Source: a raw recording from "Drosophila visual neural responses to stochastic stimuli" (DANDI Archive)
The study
The authors alter ion channel expression in single cell types of the fly's motion-detection circuit and ask how the timing of excitatory and inhibitory inputs affects the speed tuning of the direction-selective T4 (light-edge) and T5 (dark-edge) cells. Mi1 is an excitatory medulla input to T4.

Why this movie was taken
It is one of many recordings, from manipulated and control flies, of responses to visual stimuli; the clip was not chosen for what it shows and may be uneventful. It shows Mi1 neurons in the optic lobe of a living female Drosophila with a dominant-negative eag potassium channel in Mi1, by two-photon imaging (930 nm). The single grey panel is GCaMP6f fluorescence, brighter when calcium rises. It has 195 frames, each averaging 4 raw frames (317-1096 of 10105), about 0.31 s apart, covering 0 to 59.69 s of the clip at the stated 13 Hz (the series header says 3 Hz, taken to be an error). Averaging blurs fast changes. Stimulus content and times are not stored; horizontal stripes or uniform flicker are probably stray stimulus light. Frames appear already motion-corrected, which can leave black margins and jumps; bleaching is uncorrected. Smoothing is 1 px, contrast is fixed, scale is not recorded, and orientation may be rotated or mirrored.

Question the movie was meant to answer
Does calcium fluorescence in these Mi1 neurons change over time during the visual session, and if so where and with what time course?

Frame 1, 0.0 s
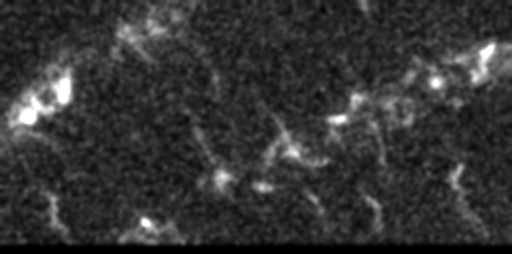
Mi1 neurons repeat once per column across the fly's medulla. Each sends a neurite from a cell body at the medulla's edge down through the layers, with arbors mainly in M1, M5 and M9/10. From other work, light increments reduce glutamate release from L1; this relieves inhibition of Mi1, which depolarises, admits calcium and excites T4 dendrites in M10. T4 compares this input with differently timed neighbouring inputs, so Mi1's kinetics help set its speed tuning. Eag carries a voltage-gated potassium current that helps repolarise membranes. Its dominant-negative form should weaken that current and could alter the size or duration of Mi1's responses, though this clip alone, without a control, cannot show that.

At the start, GCaMP6f outlines thin neurites and clumped, varicose arbors lying in broken bands, as expected where an optical plane cuts columnar cells obliquely. I cannot assign layers confidently. The brightest arbor cluster, at one edge of the tissue, surrounds darker gaps, which are probably spaces between branches, although cell bodies with dim nuclei are possible. Its brightness may reflect calcium already raised by light, more indicator or denser membrane. This frame is therefore a starting reference rather than a resting baseline, and saturation in the brightest parts could hide further rises there.

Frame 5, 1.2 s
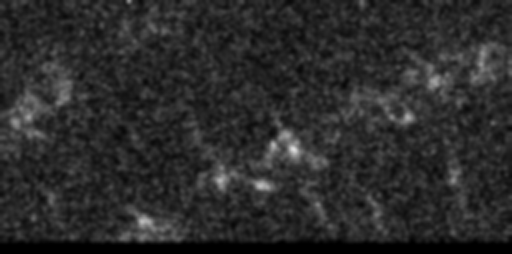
Mi1 calcium rises briefly in many processes and then falls across much of the sampled population. At 0.3 s several neurites and the arbors of the middle band brighten, while the arbor at the far end of that band is already dimming. From 0.6 to 1.2 s nearly all fade, and the brightest cluster loses about three quarters of its signal. High calcium therefore explains much of that cluster's brightness at the start.

The unlabelled background falls only about a tenth in this time, so if it reports screen light, the light was still on while calcium dropped. Mi1 or its inputs therefore probably adapted to a light increment that came before the clip: calcium channels would close and pumps and exchangers would clear calcium, with GCaMP6f unbinding slowing the visible decay. The staggered timing could reflect columns viewing different parts of the stimulus, or arbors that differ in how briefly they respond. Some central arbors and a small varicosity stay comparatively bright, which argues against a uniform detection loss, but slight focal drift could contribute.

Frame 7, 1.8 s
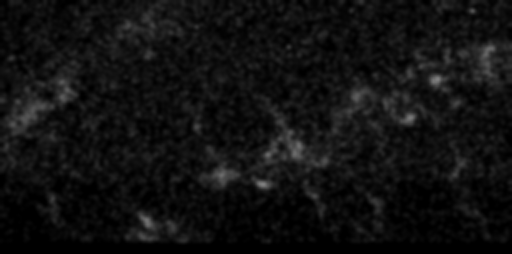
Calcium in the central Mi1 arbor continues to fall, while the rest of the sampled population shows no clear new response. Its two brightest lobes weaken between 1.2 and 1.5 s while the background stays about the same, so that step probably reflects calcium clearance, although its branches also change outline, and slight focal drift could contribute.

Much of the larger dimming by 1.8 s is not calcium: tissue without labelled processes darkens along with the arbors, as expected if stray stimulus light dropped out. Above that lower background, the central arbor, its neighbour and the small varicosity still lose about a third of their own signal, while the edge cluster loses only about a tenth. All remain distinct, so these Mi1 cells still hold some indicator signal.

If that light came from the screen, the central arbor was already losing calcium while the screen was lit, which fits adaptation; its own column's view could also have darkened. Inhibition of Mi1 by screen darkening could add to the last step, but one step does not separate it from clearance already under way.

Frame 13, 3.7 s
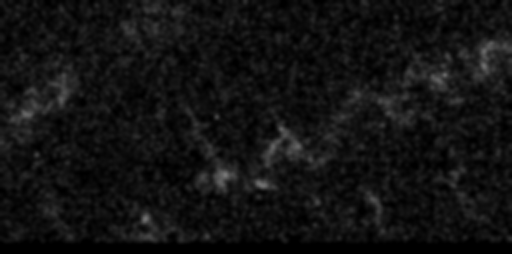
Mi1 calcium stays low and roughly steady across the sampled columns, with no population-wide response. From 2.2 to 3.4 s the unlabelled tissue is darker still, while the arbor bands and small varicosity only flicker in brightness. If the lost background was screen light, these cells spent about a second in dimmer conditions without a further clear calcium fall. Calcium was probably already near its floor, where GCaMP6f would report little additional L1 inhibition.

One neurite becomes visible above the arbor next to the central one at 2.2 s and remains traceable to 3.7 s. Calcium could have risen in that cell, but its abrupt appearance while neighbouring branches change outline fits a slight focal shift at least as well.

By 3.7 s the background rises again, but the arbors do not brighten with it, and some descending neurites fade. If light has returned, it has not yet evoked a detectable Mi1 calcium rise here; these columns may not view the brightened region, or too little time has passed.

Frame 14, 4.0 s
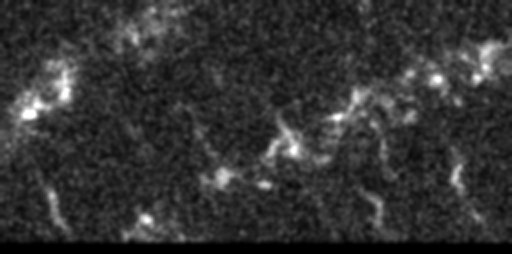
Mi1 neurons across much of the sampled population raise their calcium together within about 0.3 s, the clearest response so far. The edge cluster rises most, to over four times its previous signal above background, with lobes going from barely visible to near saturation, while several descending neurites and the far arbor band also brighten strongly. The unlabelled background rises too, but returning stray light would add a similar amount everywhere, and these processes gain far more. Focal drift is unlikely to explain such a widespread rise in structures that largely keep their positions.

The likely cause is a light increment: L1 releases less glutamate, Mi1 depolarises, and voltage-gated calcium channels open along its neurite as well as in its arbors. The background had begun rising at 3.7 s, so the missing response then probably reflected too little elapsed time, rather than columns viewing elsewhere.

The central arbor joins in, its signal above background rising two- to threefold, and the arbor next to it doubles. The small varicosity gains least, by about 1.7 times, perhaps because its column sees less of the change or its calcium was less fully cleared. Weakened Eag might enlarge or prolong this response, but its onset cannot show that.

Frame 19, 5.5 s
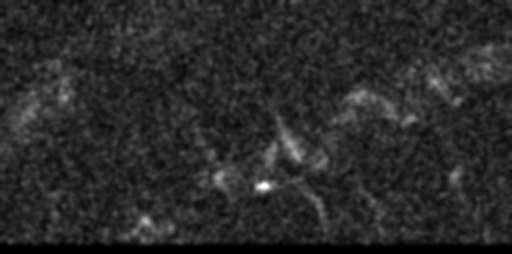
Mi1 calcium peaks at about 4.3 s in most sampled processes, then falls by 5.5 s, nearly to its pre-response level in the edge cluster but less completely elsewhere. The central arbor, already about 70% of the way up at 4.0 s, peaks with the others and still keeps over a quarter of its rise at 5.5 s. The arbor at the far end of its band behaves differently: it was highest at 4.0 s and has lost about half its rise by 4.3 s, when the edge cluster is at its peak. The same arbor also dimmed first near 0.3 s. It may respond more briefly, or its column may see the stimulus earlier; two events cannot separate these.

The fall is steepest from 4.3 to 4.9 s, when the edge cluster loses about 60% of its rise, probably as L1 inhibition returns or Mi1 adapts, calcium channels close and pumps clear calcium. Background changes too little to explain it. GCaMP6f kinetics and weakened Eag could both shape this decay, but cannot be separated here.

The small varicosity instead brightens at 5.2–5.5 s, and a neurite beside it becomes traceable. A delayed calcium rise is possible, but changing branch outlines suggest a focal shift may contribute.

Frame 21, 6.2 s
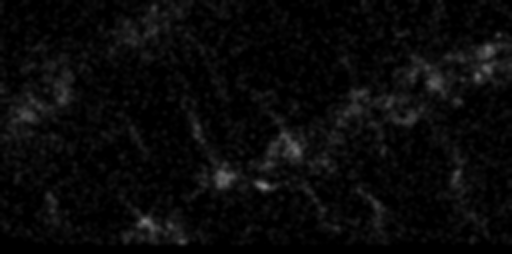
Most Mi1 processes show no clear new calcium response; the main change is probably a loss of stray screen light. Unlabelled tissue darkens sharply by 5.8 s and further by 6.2 s, and most arbors dim with it yet stay distinct. If this tracks the screen, these cells had largely cleared their calcium before the light fell, as the central arbor was already doing before 1.8 s. That favours a transient response to light onset that decays through adaptation: in other work, Mi1's GCaMP6f response to a 5 s full-field flash rises transiently and decays to a plateau within 2 s (PMC6845231). Darkening itself is therefore unlikely to have caused most of the decay, though L1 and other inputs could adapt while the light stays on and partly restore inhibition.

The small varicosity loses more than the background between 5.5 and 5.8 s, and its neighbouring neurite fades. Calcium clearance could contribute, but the altered branch outlines still suggest a focal shift.

The arbor next to the central one holds its brightness against the darker tissue, and the neurite above it becomes clearer, as at 2.2 s. With calcium peaks near 0.3 and 4.3 s, this hints at a roughly 4 s stimulus cycle, though two repeats are weak evidence.

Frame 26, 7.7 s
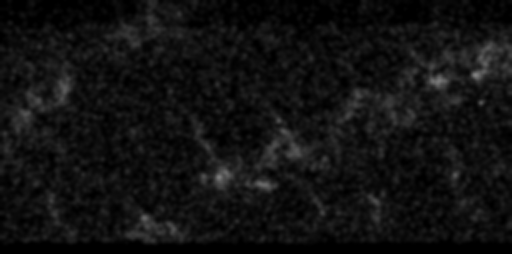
Mi1 calcium stays low and roughly steady through about 1.5 s of dim background, then a new light phase probably begins at 7.7 s, before these cells have visibly responded. From 6.2 to 7.4 s the arbor bands persist with no shared rise or fall. The small varicosity dims, recovers and peaks at 7.1 s, but nearby branches change outline too, so a slight focal shift explains this at least as well as a calcium event.

At 7.7 s unlabelled tissue brightens while most arbors and neurites do not, and some fade. A strip of tissue along one edge stays dark yet still shows an arbor, so it is not an empty margin. Screen light probably came on partway through a scan, late in this averaged frame, giving Mi1 well under 0.1 s to respond.

The background also rose at 3.7 s, just before the population response. This return 4.0 s later strengthens the case for a 4 s cycle; a calcium rise by about 8.0 s would support it further.

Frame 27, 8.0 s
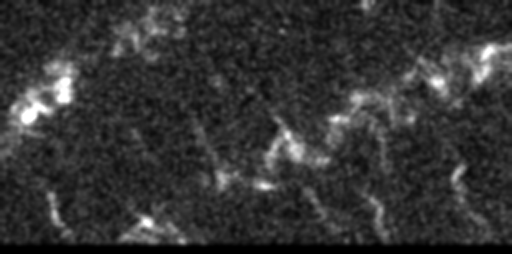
Mi1 neurons across much of the sampled medulla raise their calcium again within about 0.3 s, fulfilling the prediction of a response by 8.0 s and strengthening the case for a roughly 4 s stimulus cycle. The edge cluster again rises most, with its lobes going from faint to near saturation, so further increases there may be hidden. The far arbor band and several descending neurites also brighten well beyond the unlabelled background.

The background rise at 7.7 s again came just before the calcium rise, and the strip that was dark then has now brightened. This fits screen light starting during that scan, L1 inhibition falling and voltage-gated calcium entry following along Mi1 arbors and neurites.

One compact arbor at the foot of a thin neurite, next to the central arbor, gains only about half again above background while the edge cluster rises roughly sixfold. At 4.0 s the same arbor had doubled, so its weaker start is not a fixed property. Its column may be driven a little later this time, but its narrower outline also allows a slight focal shift.

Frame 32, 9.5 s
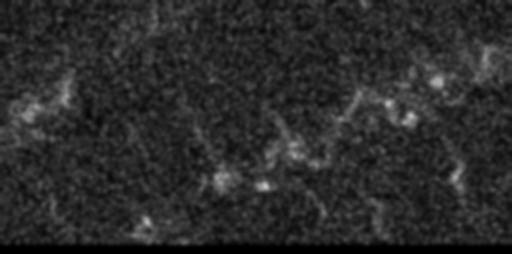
Mi1 calcium peaks across most sampled cells at about 8.3 s, then clears to a low level by 9.5 s, repeating the response that peaked at 4.3 s. The compact arbor that had gained only modestly at 8.0 s now brightens strongly with its neurite, so it responds slightly late rather than weakly. The far arbor has already lost most of its rise by 8.3 s, while the central arbor peaks. This order has now appeared three times, which favours a real difference between these arbors over chance focal drift: the far arbor may see the stimulus earlier, or respond more briefly to the same light.

The edge cluster has lost roughly half its rise by 8.9 s, and the central arbor about two thirds, before both fade more slowly. The background changes much less, so the arbors are shedding calcium while screen light probably persists, again favouring adaptation within a light phase. The small varicosity and one far-side neurite peak later, at about 8.6 s, and fade later, perhaps because their calcium clears more slowly or their columns are driven later.

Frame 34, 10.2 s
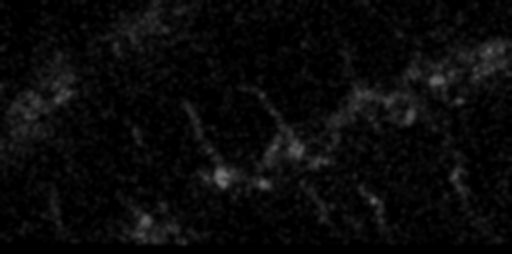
Mi1 cells show no shared calcium rise as the screen light apparently goes off. Unlabelled tissue darkens sharply by 9.8 s and further by 10.2 s, 4.0 s after the same loss began at 5.8 s and 8.0 s after that at 1.8 s. With rises at 3.7 and 7.7 s, this supports about 2 s of light alternating with 2 s of darkness. Mi1 calcium had mostly cleared before each observed darkening, so adaptation during the light remains the likelier cause of the decay. The lack of a population response to darkening fits Mi1's known ON selectivity.

The small varicosity and one far-side neurite lose more signal than the background, so their slower calcium clearance probably continues, although changing outlines also suggest focal movement. The arbor next to the central one nearly holds its brightness, and its neurite stands out again, as at 2.2 and 6.2 s. Recurrence at this phase makes random drift less likely, but better contrast in darkness, stimulus-linked movement or a small local calcium rise could each explain it.

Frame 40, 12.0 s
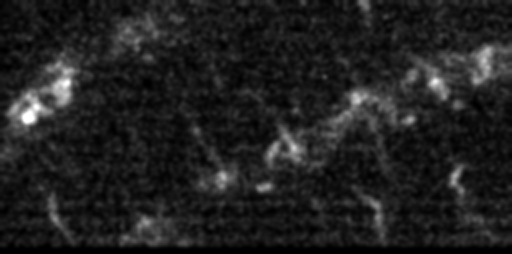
Mi1 neurons keep calcium low through the rest of the dark phase, then rise together by 12.0 s, the third clear onset at a 4 s interval. From 10.2 to 11.4 s the arbors only flicker, so screen darkening evokes no visible population response. At 11.7 s the background brightens faintly, only in tissue toward one side of the scan, while the labelled processes do not. Light therefore probably arrived during the last part of that averaged frame, again too late for a visible Mi1 response.

The stimulus itself has changed: the background at 12.0 s returns to only about half its earlier lit level and carries fine stripes. Even so, the edge cluster goes from barely visible to near saturation, nearly as bright as at 8.0 s, and the far arbor band and several descending neurites gain much more than the background. A step from darkness to this dimmer light is evidently still enough to lift L1 inhibition and admit calcium along whole cells, although saturation limits the comparison.

The compact arbor and its thin neurite again gain less at first, about half again above background. Two modest starts in three pulses make a later drive possible, but slight focal shifts remain an alternative.

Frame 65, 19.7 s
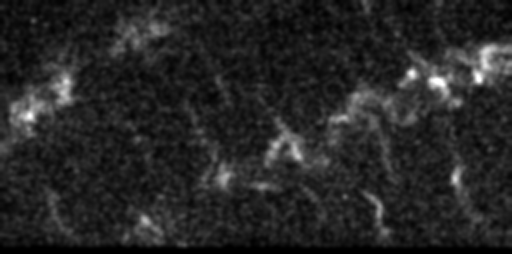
Mi1 calcium peaks at about 12.3–12.6 s and then clears while the light stays on, so the 4 s rhythm ends because the stimulus changes. The edge cluster has lost about two thirds of its rise by 13.2 s and is near its floor by 14.8 s. The central arbor fades more slowly, and the far arbor, which dimmed early in the previous pulses, instead stays raised until about 14.2 s. Its brief responses were therefore not fixed.

The striped, half-level background continues until 16.9 s with no dark phase. Without darkness there is no new large light increment at 16.0 s, when another pulse would have been due, and the edge cluster duly stays low apart from a small rise at 15.4 s. Adapted Mi1 cells in steady light explain this without fatigue or an Eag effect.

From 17.2 s the stripes give way to broad bands and a background that changes from frame to frame, as expected if the light now fluctuates faster than a scan. Mi1 answers with repeated brief rises: the edge cluster is high at 18.2 s and again at 19.4–19.7 s, lower between, while the central arbor, far band and several neurites join at 19.4–19.7 s. The edge cluster is weaker than at 12.0 s but the far band stronger, so columns are probably driven differently, though focus may contribute.

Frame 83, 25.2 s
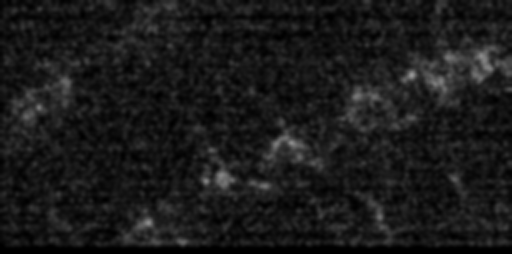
Mi1 calcium now varies by region rather than rising and falling as one population. At 20.6 s it increases together in the edge cluster, the central arbor and the far arbor band, and several neurites brighten with them. By 21.5 s all have partly faded. Then the two sides separate: at 22.2–22.5 s the edge cluster drops almost to its floor and the central arbor loses half its signal, while the far end of the band climbs to saturation and stays high until 23.1 s.

That rise comes against a slightly darker background, so stray light cannot explain it, and the tissue holds its position well enough that a shift is an unlikely main cause. It coincides with the return of fine stripes and a steadier light level, as during 12.0–16.9 s. Probably the new stimulus excites columns feeding the far band while removing the fluctuating drive from those feeding the edge cluster, each Mi1 following its own L1 and other inputs; the pattern on the screen is unknown.

The far band declines after 23.4 s with a partial recovery at 24.0 s, and most arbors are low by 25.2 s. Averaged frames 0.3 s apart cannot give fast kinetics or an Eag effect.

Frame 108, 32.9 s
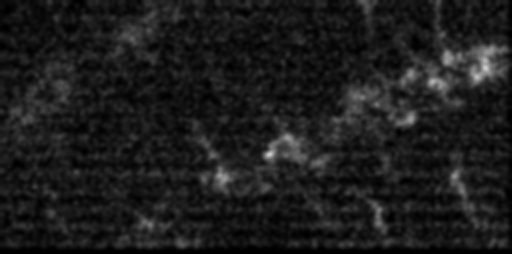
Mi1 neurons stay low under steady striped light, then respond in repeated brief rises once the light fluctuates again. Calcium is modest until 26.8 s. At 27.1 s the stripes vanish, the background brightens, and arbors on both sides of the tissue rise together, the edge cluster more than doubling. By 27.7 s the background has fallen by more than half and this calcium has cleared, as expected if Mi1 follows light increments through reduced L1 inhibition.

Further broad rises come at 28.6 and 29.5 s, the second with a strong gain in one far-side neurite. That neurite still shines at 30.5 s although the tissue around it is at its darkest, so stray light cannot explain its signal; a real calcium rise is likely, though focus could add to it.

The two sides then diverge. Fine stripes return at 32.0 s, with both sides briefly raised. At 32.3 s the edge cluster falls by nearly half while the arbors toward the far end of the band stay raised, and by 32.9 s they brighten as the edge cluster nears its floor. This repeats the split seen at 22.5 s under the same kind of light, so it probably follows the stimulus. Two neurites appear above the band by 32.9 s, however, so tissue movement may exaggerate it.

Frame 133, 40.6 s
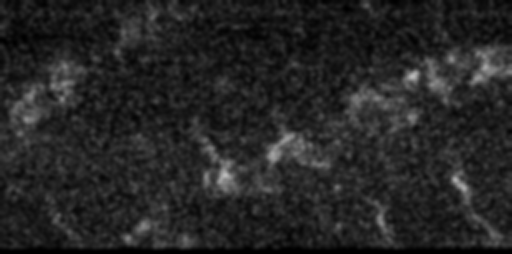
Mi1 calcium first rises unevenly across columns, then returns to a broad, brief response. At 34.2 s the band beyond the central arbor brightens strongly, including an arched arbor, and much of it stays raised at 35.4 s, while the edge cluster gains little. Most of the band has cleared by 36.9 s, as the edge cluster brightens slightly. The fine stray-light stripes also vanish, so the stimulus probably changed.

By 38.2 s the edge cluster is near saturation, and the band and several neurites brighten with it. Arbors crossing the darkest tissue are bright too, so stray light cannot explain this. L1 inhibition probably fell across many columns, as in the early pulses. These cells therefore still respond strongly late in the clip, with no sign of lasting fatigue.

Most calcium signal is lost by 39.4 s, though blurred outlines suggest a focal shift exaggerates the fall, and the compact arbor fades less. By 40.6 s several arbors and a far-side neurite partly recover; a weaker response is possible, but the background has risen too.

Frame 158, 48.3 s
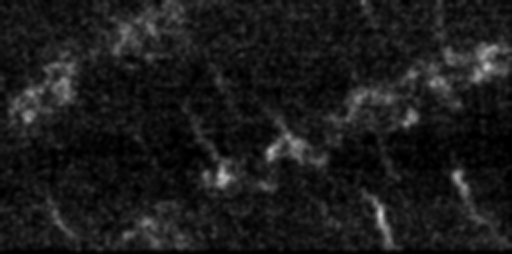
Mi1 neurons give two broad calcium rises, at 40.9 and 41.8 s, then respond region by region. At 40.9 s one far-side neurite reaches saturation and arbors on both sides brighten. At 41.8 s the edge cluster is near saturation again, with the far end of the band and several neurites, and the central arbor is about as bright as in the early pulses, while the arched arbor gains little. The cluster's lobes and gaps sharpen too, so focus may exaggerate its gain, but not the uneven pattern. L1 inhibition probably fell across many columns at once. Most of this calcium signal is gone by 43.1 s, although one arbor near the far end peaks late, at 42.8 s.

By 44.3 s the arched arbor brightens strongly and the edge cluster only partly, while the central and compact arbors stay low. Fine stray-light stripes, back since about 41.8 s, accompanied this arbor's dominance at 34.2 s too, so this stimulus probably drives its column more.

All sides are dim by 45.8 s. The stripes end about 47.1 s as the edge cluster recovers, peaking at 47.4 s; by 48.3 s the central arbor and several neurites brighten, some against darker tissue. That suggests staggered calcium entry, although sharper outlines allow a focal contribution.

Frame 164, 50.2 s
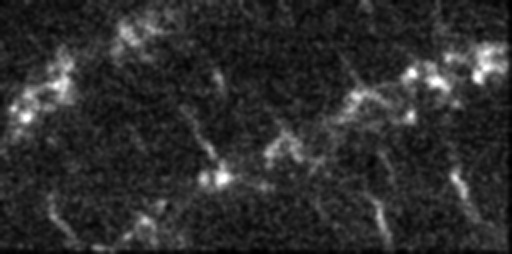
Mi1 calcium rises briefly in some columns, falls to a shared low, then rises broadly by 50.2 s. At 48.9 s the edge cluster and several arbors along the band brighten. The edge cluster holds its signal at 49.2 s while much of the band fades, which again fits separate column drive. Nearly all processes are dim by 49.8 s.

Within the next 0.3 s the edge cluster, far end of the band, compact arbor and several neurites brighten, about doubling above a background that itself rises by about a fifth. The added stray light is too small to explain the gain but suggests a light increment. L1 inhibition probably fell across many columns together, letting calcium into Mi1 arbors and neurites. The compact arbor joins without the lag it showed at 8.0 and 12.0 s, so that lag probably depended on the stimulus or focus rather than on slow kinetics of its own.

The central arbor gains less. Branches blurred at 49.5–49.8 s sharpen abruptly, and a narrow margin shows the tissue shifted, so refocusing probably exaggerates the rise.

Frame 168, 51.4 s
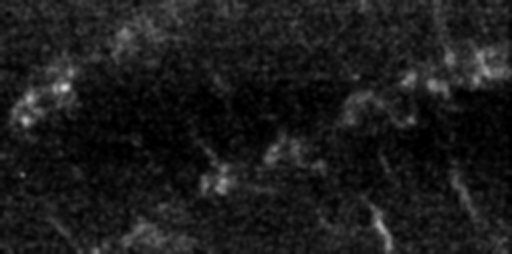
Mi1 calcium from the broad response peaks region by region, then clears over about a second. The compact arbor, the arched arbor, much of the band and several neurites are already past their brightest by 50.5 s, when the edge cluster holds near its peak and the upper arbor beside it is still gaining. These opposite changes fit columns driven about 0.3 s apart, although shifting neurite outlines leave room for a focal contribution.

By 50.8 s nearly all arbors have dimmed, probably as calcium channels close through adaptation or returning L1 inhibition, and pumps clear calcium. Blurring exaggerates that step, since several branches sharpen again at 51.1 s without regaining their peak brightness.

At 51.4 s a broad band of tissue darkens, probably from lost stray light, which explains part of the dimming there. The upper arbor beside the edge cluster fades outside that band, so its loss needs calcium clearance or defocus. One descending neurite below the arched arbor recovers at 51.1 s and stays fairly bright, perhaps through separate drive.

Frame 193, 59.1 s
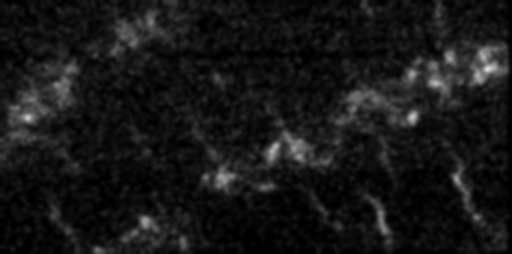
Mi1 neurons first respond column by column, fall to a shared low, then raise calcium broadly again. By 52.6 s the arbors beyond the arched one, toward the end of the band, brighten strongly while the group across the unlabelled gap fades, so local drive fits better than a shared gain. By 53.8 s the outermost of these arbors has dimmed and the arched arbor is raised. Fine stray-light stripes are back, as at 34.2 and 44.3 s, which strengthens its link to that stimulus. Most calcium signal has cleared by 55.4 s and stays low at 56.6 s.

By 57.8 s the stripes have gone and both sides and several neurites brighten, as at 38.2 s after a similar change, probably through a shared loss of L1 inhibition. At 59.1 s the central arbor and a lobe beside the arched arbor gain despite darker background, while the group across the gap dims. This suggests staggered calcium entry, although sharper outlines and a new margin suggest refocusing contributes. Responses persist to the end; an Eag effect remains untestable without controls.

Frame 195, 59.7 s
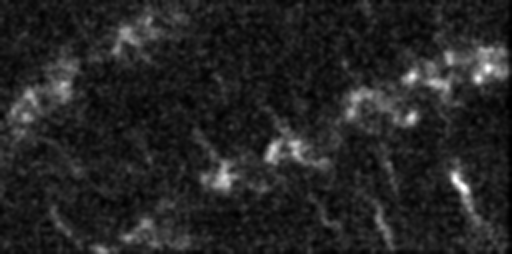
Mi1 calcium rises most in one cell while the arbors along the band gain more moderately. The neurite below the far end of the band nearly doubles by 59.4 s and stays near saturation at 59.7 s, far beyond the modest background rise, so stray light cannot explain it. Its neighbouring neurites do not share the gain, which fits local light relieving L1 inhibition in its own column. The upper stretch gains most, but the lower stretch also brightens, which favours a calcium rise along the neurite; a slight tilt into focus could still account for part of the change.

The central, compact and arched arbors and several along the band gain roughly a third to a half above background from 59.1 to 59.7 s, and the upper arbor across the gap a similar amount, while the edge cluster changes less. The rise is slower and less uniform than the early pulses, perhaps because the light is fluctuating rather than stepping from darkness, or because calcium was already raised.

Across the clip, Mi1 calcium clearly changes: first in shared, transient pulses about 4 s apart, later in mixed local and broad responses.

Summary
Mi1 neurons, one per medulla column, carry ON signals to T4. From other work, light reduces L1 glutamate release, relieving inhibition so that Mi1 depolarises and admits calcium; GABA receptors also contribute (PMC6845231). GCaMP6f here reported high calcium near 0.3 s, then shared pulses peaking near 4.3, 8.3 and 12.3–12.6 s. Background light came on just before the observed onsets and, through 10.2 s, went off about 2 s later. Calcium had mostly cleared by then (5.5 s), so Mi1 or its inputs probably adapted during the light; darkening evoked no shared rise (10.2 s).

From 12.0 s the light returned to only half its level and did not go off again, so no pulse followed at 16.0 s. Steady, striped light then alternated about every 5 s with fluctuating light. The edge cluster gave repeated rises in the fluctuating periods (20.6, 27.1, 38.2, 50.2 s), whereas arbors toward the far end often dominated under stripes (22.5, 34.2, 52.6 s). At 59.7 s one neurite shone most strongly. How weakened Eag shaped any of this cannot be judged without matched controls.

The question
Yes: Mi1 calcium changes over time, but the movie answers where and with what time course only partly. The early pulses are clearest. At 4.0, 8.0 and 12.0 s the edge cluster, far arbor band and descending neurites gain far more than the background, within about 0.3 s. After the 4.3 and 8.3 s peaks, the edge cluster loses roughly half its rise in 0.6 s and is within about a fifth of baseline by 1.2 s; other arbors clear more slowly or faster. Averaging and GCaMP6f kinetics limit these values. In the later fluctuating periods, edge-cluster brightness follows background light about one frame (0.3 s) earlier (correlation about 0.6), which supports light as its cause. Focus shifts, saturation, stray light and missing stimulus times prevent firm amplitudes, latencies or layer assignments.

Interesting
1. Mi1 calcium decayed while light apparently persisted (4.3–5.5, 8.3–9.5 and 12.3–14.8 s). This could mean adaptation in Mi1 or in its inputs. I am confident of the timing, less of the cause. Recording stimulus times, matching light duration in control flies and imaging L1 glutamate release and Mi1 voltage would test it.

2. The edge cluster and the far part of the band favoured different stimulus periods, moving in opposite directions at 22.5 s. Their columns may view different parts of a pattern, or differ in inputs. I am moderately sure the split follows the stimulus, because it recurs; mapping receptive fields would test the reason.

3. The far arbor dimmed early in three pulses but stayed raised after 12.0 s, while the compact arbor started weakly at 8.0 and 12.0 s but not at 4.0 or 50.2 s. These timings are therefore not fixed cell kinetics. My confidence is low for the compact arbor, because focus shifted. Fast volumetric imaging with a calcium-insensitive red marker would separate calcium from movement.

